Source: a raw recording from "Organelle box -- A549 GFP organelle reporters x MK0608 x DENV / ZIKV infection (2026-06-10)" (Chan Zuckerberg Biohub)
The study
Live A549 human lung adenocarcinoma cells carry one GFP organelle marker and one mCherry virus reporter. Wells combine MK-0608, an inhibitor of viral genome replication, or DMSO vehicle with no infection or dengue or Zika virus.

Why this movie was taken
It is one field of the Zika plus MK-0608 (30 uM) arm. Others with this marker show Zika with DMSO and uninfected cells with either treatment; nobody chose this field for what it shows. Top left: GFP-SEC61B (endoplasmic reticulum). Top right: label-free phase, one plane. Bottom left: mCherry pAL17, a Zika translocation sensor; from general knowledge, not the record, such sensors are ER-anchored and enter the nucleus once cut by viral protease. Bottom right: merge, GFP green, mCherry magenta. Four frames at 0, 6, 12 and 18 h after the first; filming began a few hours after virus was added, dose not given. 0.352 µm per pixel. GFP is a maximum projection that may miss part of the cell depth. Contrast is fixed, gamma 0.7, and bright parts can saturate. Bleaching, drift and focus are uncorrected; cells may move, divide or detach between frames.

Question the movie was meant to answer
In Zika-exposed cells given MK-0608, do the ER marker, the sensor's distribution and the cells' appearance change over 18 h, and if so, in which cells and when?

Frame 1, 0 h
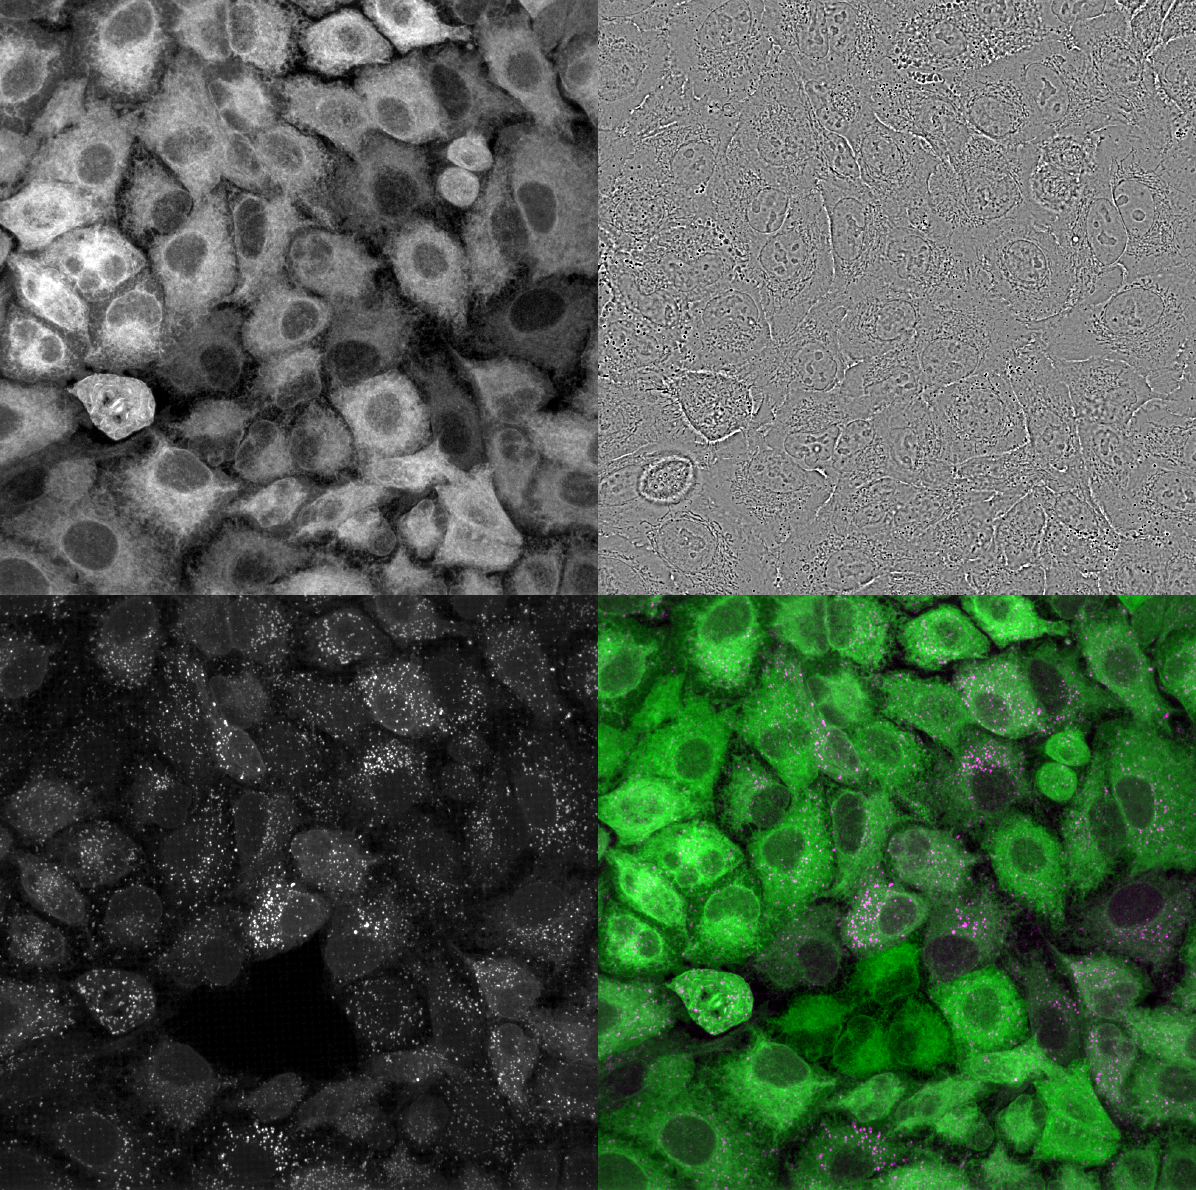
These A549 cells form a nearly continuous epithelial sheet. GFP-SEC61B, a subunit of the protein translocation channel, marks the ER where Zika RNA is translated and replication compartments are built. Incoming RNA can be translated directly, but abundant viral protease normally depends on genome amplification by the NS5 polymerase. MK-0608, a nucleoside analogue, should block that amplification, so the experiment asks whether the ER stays normal and the sensor stays uncut.

At this point most cells have a spread, reticular ER that thins toward the periphery and outlines a dark nucleus. ER marker levels vary widely between neighbours, probably because expression differs. The sensor shows bright cytoplasmic puncta over a weaker diffuse signal that traces the nuclear rim in several cells, as expected for an ER-anchored protein. Uninfected wells show the same puncta, so they are a property of the reporter rather than of infection; they may be aggregates or mCherry persisting in lysosomes. Nuclei carry only a faint haze, no brighter than the cytoplasm around them and like that in uninfected cells, so cleavage is not evident. A patch of GFP-positive cells lacks sensor signal and cannot report infection.

Two small, rounded neighbours are probably recent daughter cells. One contracted, angular cell has dense ER and sensor excluded from a small central zone, no visible nuclear outline and retraction fibres, so it is probably entering mitosis. Phase also shows one rounded cell nearby. A few cells in a bright cluster have rounded ER-free spaces, more likely lobes of the nucleus than vacuoles because nucleoli lie in that region; lobed nuclei also occur in uninfected wells.

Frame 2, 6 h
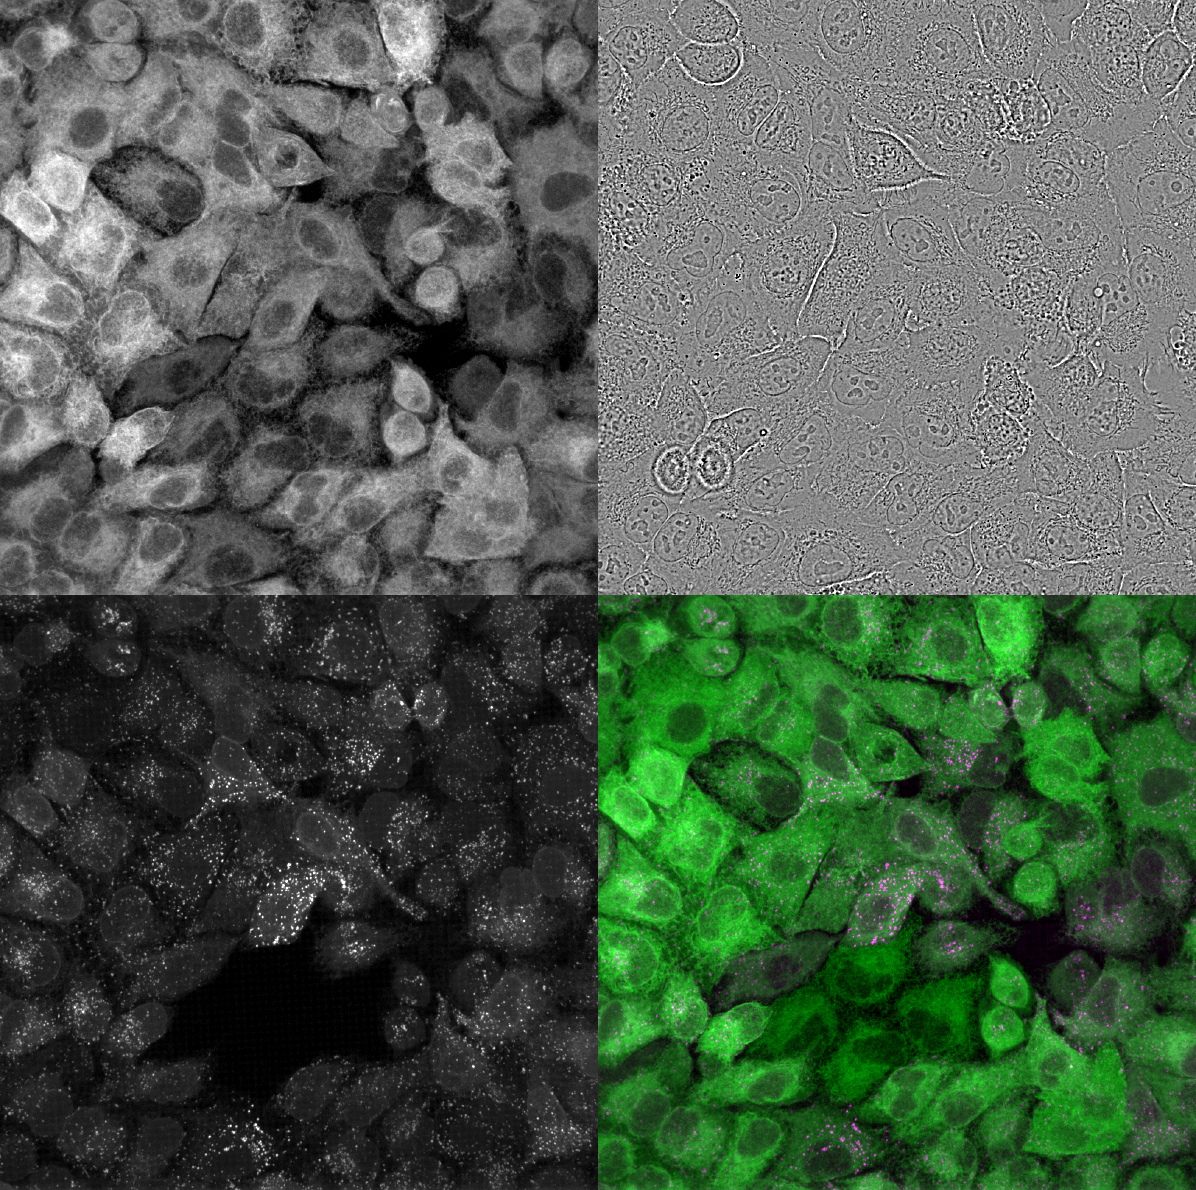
The sheet is still proliferating, with no clear sign of viral protease activity. Several compact pairs with dense ER have appeared where single spread cells lay, probably new daughters. One pair, near the top of the field, has sensor signal concentrated between its two cells, suggesting a late-cytokinesis bridge. In phase, two touching rounded cells now sit where a single rounded cell lay at 0 h, most simply a division. The two rounded neighbours from 0 h seem to have flattened into spread cells, supporting the daughter reading. The contracted cell with the excluded central zone is gone and two smaller, sensor-positive cells lie near its position, as expected if it was in mitosis, though 6 h gaps make lineage uncertain. Another angular cell now has the same look, with ER and sensor cleared from a small central zone.

The sensor remains punctate, and typical nuclei are still dimmer than the cytoplasm around them, as in uninfected wells. The ER stays mostly reticular, and the rounded ER-free spaces in the bright cluster are less evident, arguing against progressive vacuolation. A few cells have brighter ER beside the nucleus, but uninfected cells can too. By this time in the Zika-DMSO well, dense juxtanuclear ER is common and some nuclei have already filled with sensor. The drug-treated cells are therefore behind untreated infection, which fits suppressed amplification, although this field alone could not exclude few infected cells. The sensor-negative patch persists as its cells spread.

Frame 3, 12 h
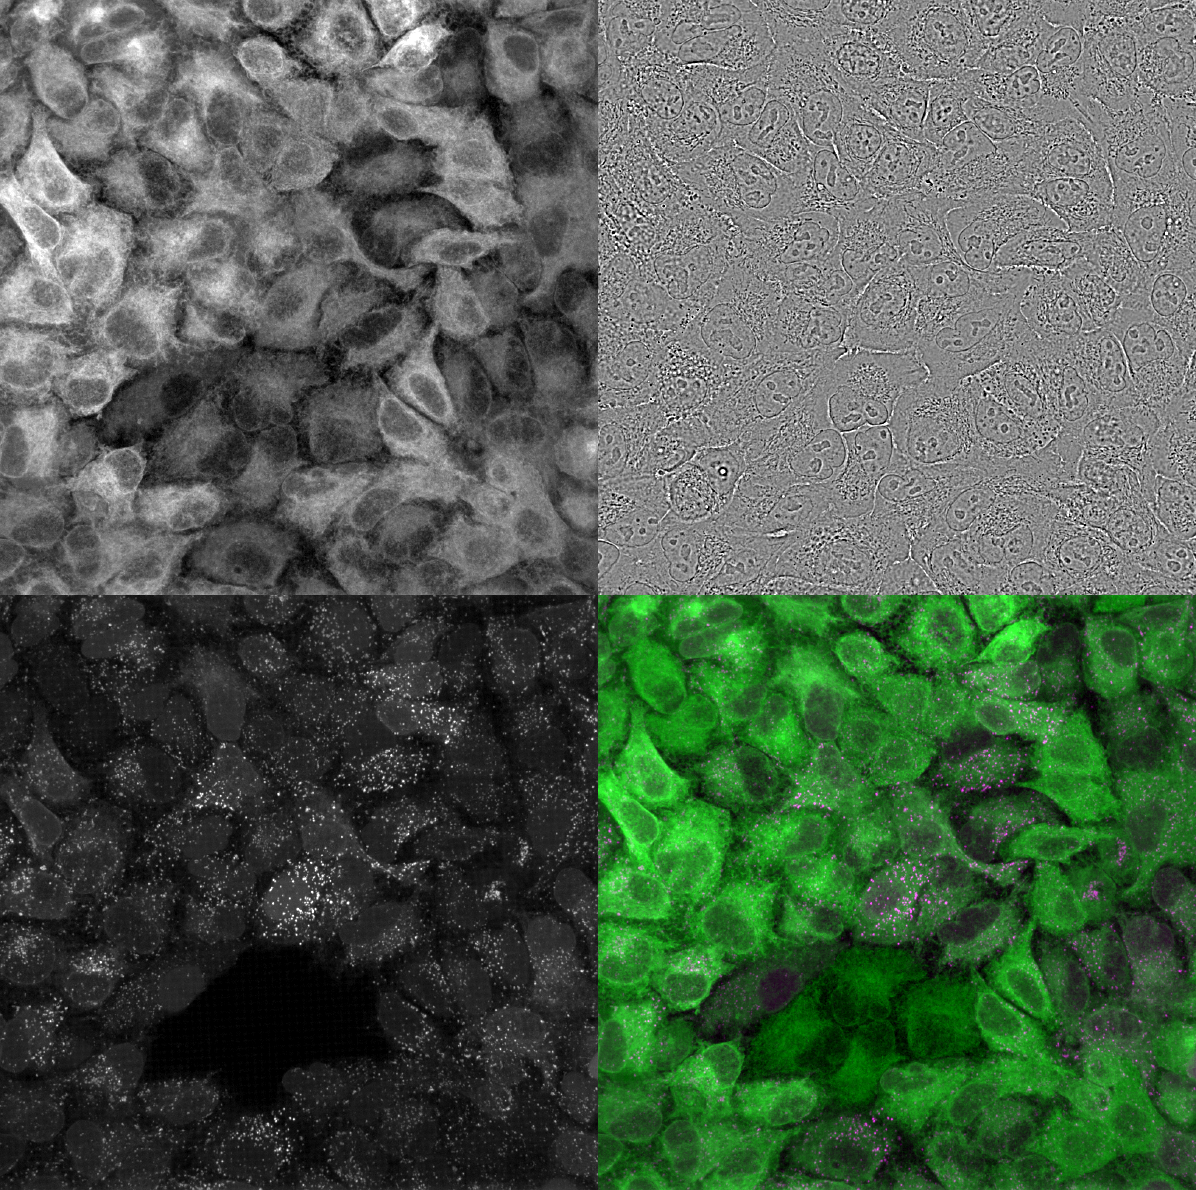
Signs of Zika activity appear in a few cells, while most of the sheet is still dividing and packing. The clearest is a cell at the right edge whose nucleus now holds about 2.5 times the sensor of its surroundings, beside a patch of brightened ER. In the upper-left corner several neighbours also have compact, bright GFP-SEC61B spots against their nuclei. In other Zika-infected cells, ER clusters grow, merge and converge beside the nucleus, enriched in viral proteins and double-stranded RNA (PMC10754076), so these are probably early replication compartments. Uninfected cells given MK-0608 have looser perinuclear ER and fewer such spots, so crowding or drug alone is less likely to explain them.

Most nuclei show no general rise in pAL17: their haze remains below the cytoplasmic level, as in uninfected wells. A low-GFP cell bordering the sensor-negative patch is a possible exception, because its nucleus was barely distinguishable at 6 h and now stands out from its cytoplasm. This could be early cleavage, or a little unanchored mCherry made visible where cytoplasm is thin. Puncta persist. In the Zika-DMSO well, by contrast, many nuclei are already strongly filled at this time.

The compact pair beside the sensor-negative patch has elongated and flattened, as have two rounded cells near the small gap, supporting the reading of new daughters. Cells now largely cover that gap. GFP-SEC61B elsewhere remains reticular around intact nuclei, without cytopathic rounding.

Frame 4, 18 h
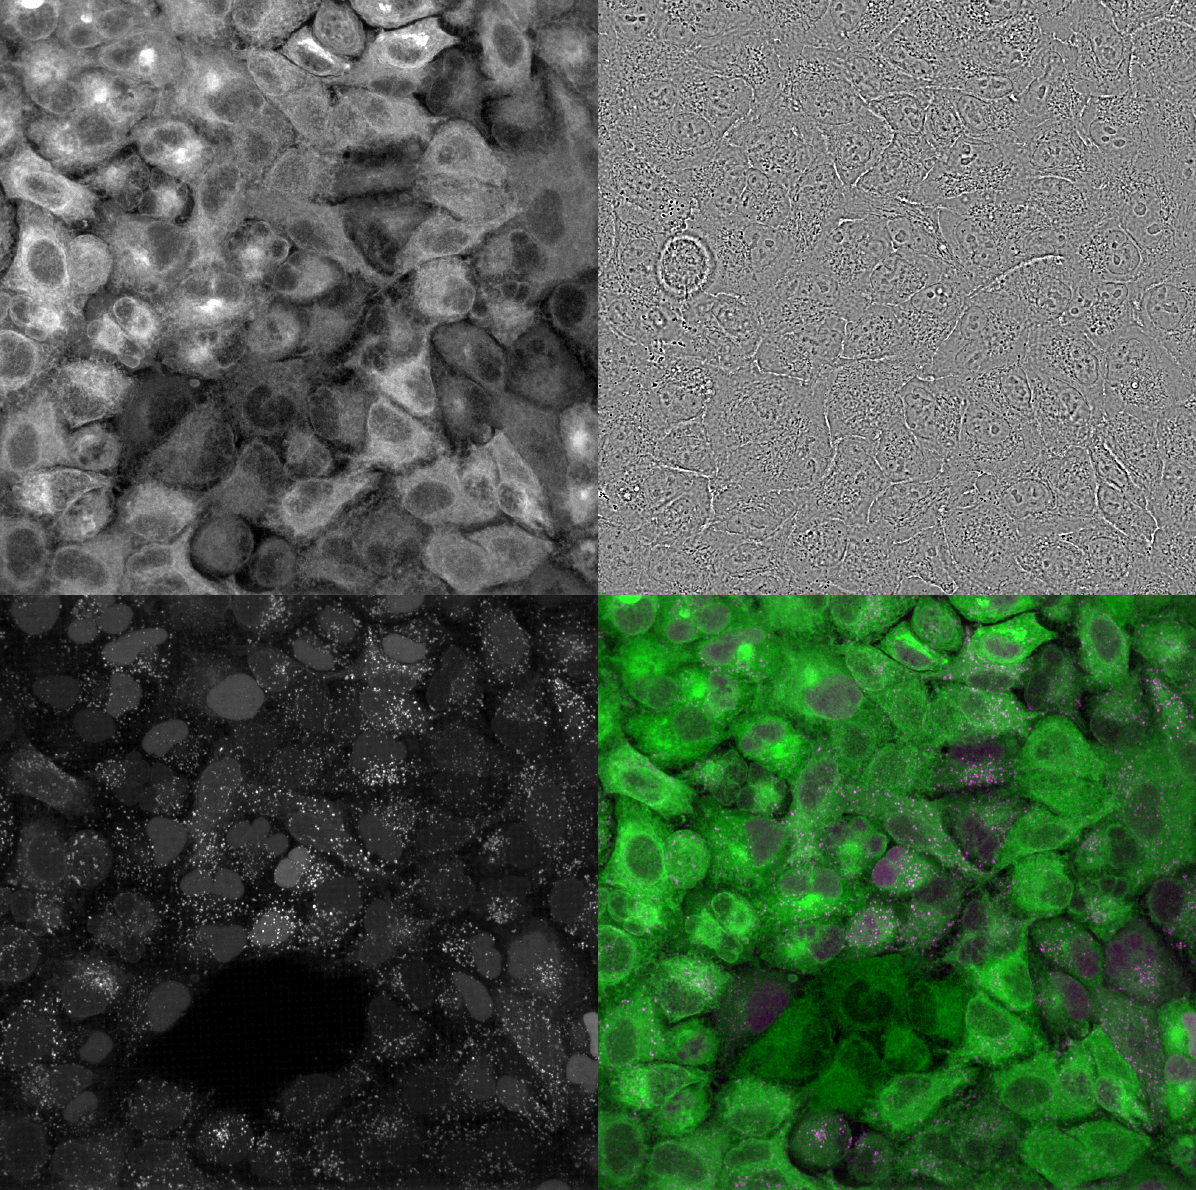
Zika protease is probably now active in many cells, with their ER reorganising at the same time. pAL17 fills many nuclei well above their cytoplasm, most strongly near the centre and right edge, where single nuclei reach roughly three to seven times the surrounding signal. The low-GFP cell beside the sensor-negative patch has also brightened, its nucleus about two-thirds above its 6 h level. The diffuse cytoplasmic signal around the filled nuclei is low while puncta remain, consistent with the soluble sensor having moved rather than simply more being made. Uninfected wells, with drug or vehicle, show no such filling over the same 18 h.

In several of these cells, especially in the upper left, centre and right edge, GFP-SEC61B has gathered into a dense juxtanuclear mass, often against a displaced, indented or lobed nucleus. The right-edge and upper-left regions that had bright juxtanuclear ER at 12 h now have denser masses. Zika gathers ER this way in other cells, where the masses contain viral proteins and double-stranded RNA (PMC10754076). Uninfected MK-0608 cells lack comparable masses but do have some lobed nuclei, so the ER masses point to infection more strongly than nuclear shape does.

MK-0608 therefore probably delayed or only partly blocked amplification: in the Zika-DMSO well, filled nuclei appear by 6 h and are widespread by 12 h. Other cells here keep reticular ER and little nuclear sensor, so the response is asynchronous. The sheet stays continuous; one newly rounded cell may be dividing or dying.

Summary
Zika RNA is translated and copied at the ER, and viral protease made there should release pAL17 to the nucleus; related ER-anchored reporters work this way (PMC9640912). MK-0608 should limit protease by blocking genome amplification. At 0 and 6 h, the A549 sheet looked largely unaffected: GFP-SEC61B was mostly reticular, pAL17 was punctate with faint nuclear haze like that of uninfected cells, and compact pairs suggested continuing division. At 12 h most nuclei were unchanged, but a right-edge cell had a sensor-filled nucleus beside brightened ER, and several upper-left cells had compact juxtanuclear ER. By 18 h, pAL17 filled many nuclei, and several of these cells had a dense juxtanuclear ER mass, often against an indented or lobed nucleus. Neighbours with reticular ER and little nuclear sensor show that the response was asynchronous. The sheet stayed continuous, without widespread rounding or loss. Uninfected MK-0608 fields showed neither nuclear filling nor comparable masses, while a Zika-DMSO field showed both by 6 h and more strongly later. The likely explanation is infection that MK-0608 delayed or weakened but did not prevent. In other cells this compound inhibited Zika with half-maximal values of about 1 to 20 µM depending on the assay (PMC4862633), so incomplete inhibition at 30 µM is plausible. Neither replication nor viral protein was measured here, and expressed Zika nonstructural proteins alone can cluster ER (PMC10754076).

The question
Yes, in a subset of cells. Both reporters change, first in a few cells at the right edge and upper left at 12 h and then in many at 18 h, especially in the centre, upper left and right edge. In scored nuclei, median sensor relative to adjacent cytoplasm was 0.7 to 0.8 through 12 h and about 1.0 at 18 h. It stayed near 0.7 to 0.9 in uninfected wells, but reached about 1.0 at 6 h and 2.1 at 12 h in Zika-DMSO. A second field of this well also shows isolated filling at 12 h and much more at 18 h. Phase shows a crowded but intact sheet, with one newly rounded cell at 18 h. The comparison supports a delay of roughly 6 h or more, but it rests on one Zika-DMSO field, sparser than this one, and fields of a well are not independent replicates. The 6 h gaps prevent exact onset times and secure tracking of most cells.

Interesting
1. Nuclear shape and sensor entry may separate. At 18 h, two small, closely apposed cells on the left, probably new daughters, have several rounded ER-free spaces but little nuclear sensor. Similar spaces existed at 0 h, and lobed nuclei occur in uninfected wells with drug or vehicle. Some lobing is therefore pre-existing or mitotic rather than viral. Moderate confidence; test with a DNA stain and NS3 staining.

2. pAL17 puncta persist beside filled nuclei and are equally present in uninfected wells. They may be lysosomal mCherry or aggregates that protease cannot reach, leaving ER-anchored sensor to report cleavage. Persistence is clear, but its cause is uncertain. Test with LAMP1 colocalisation and a cleavage-dead sensor.

3. The sensor-negative cells stay together for 18 h and keep largely reticular ER, without the dense masses seen nearby. They may be a clone that lost or silenced pAL17, and either escaped infection or respond differently because they lack the sensor. Moderate confidence for the pattern, low for the cause. Test with NS3 staining and viral RNA FISH in mixed sensor-positive and sensor-negative cultures.

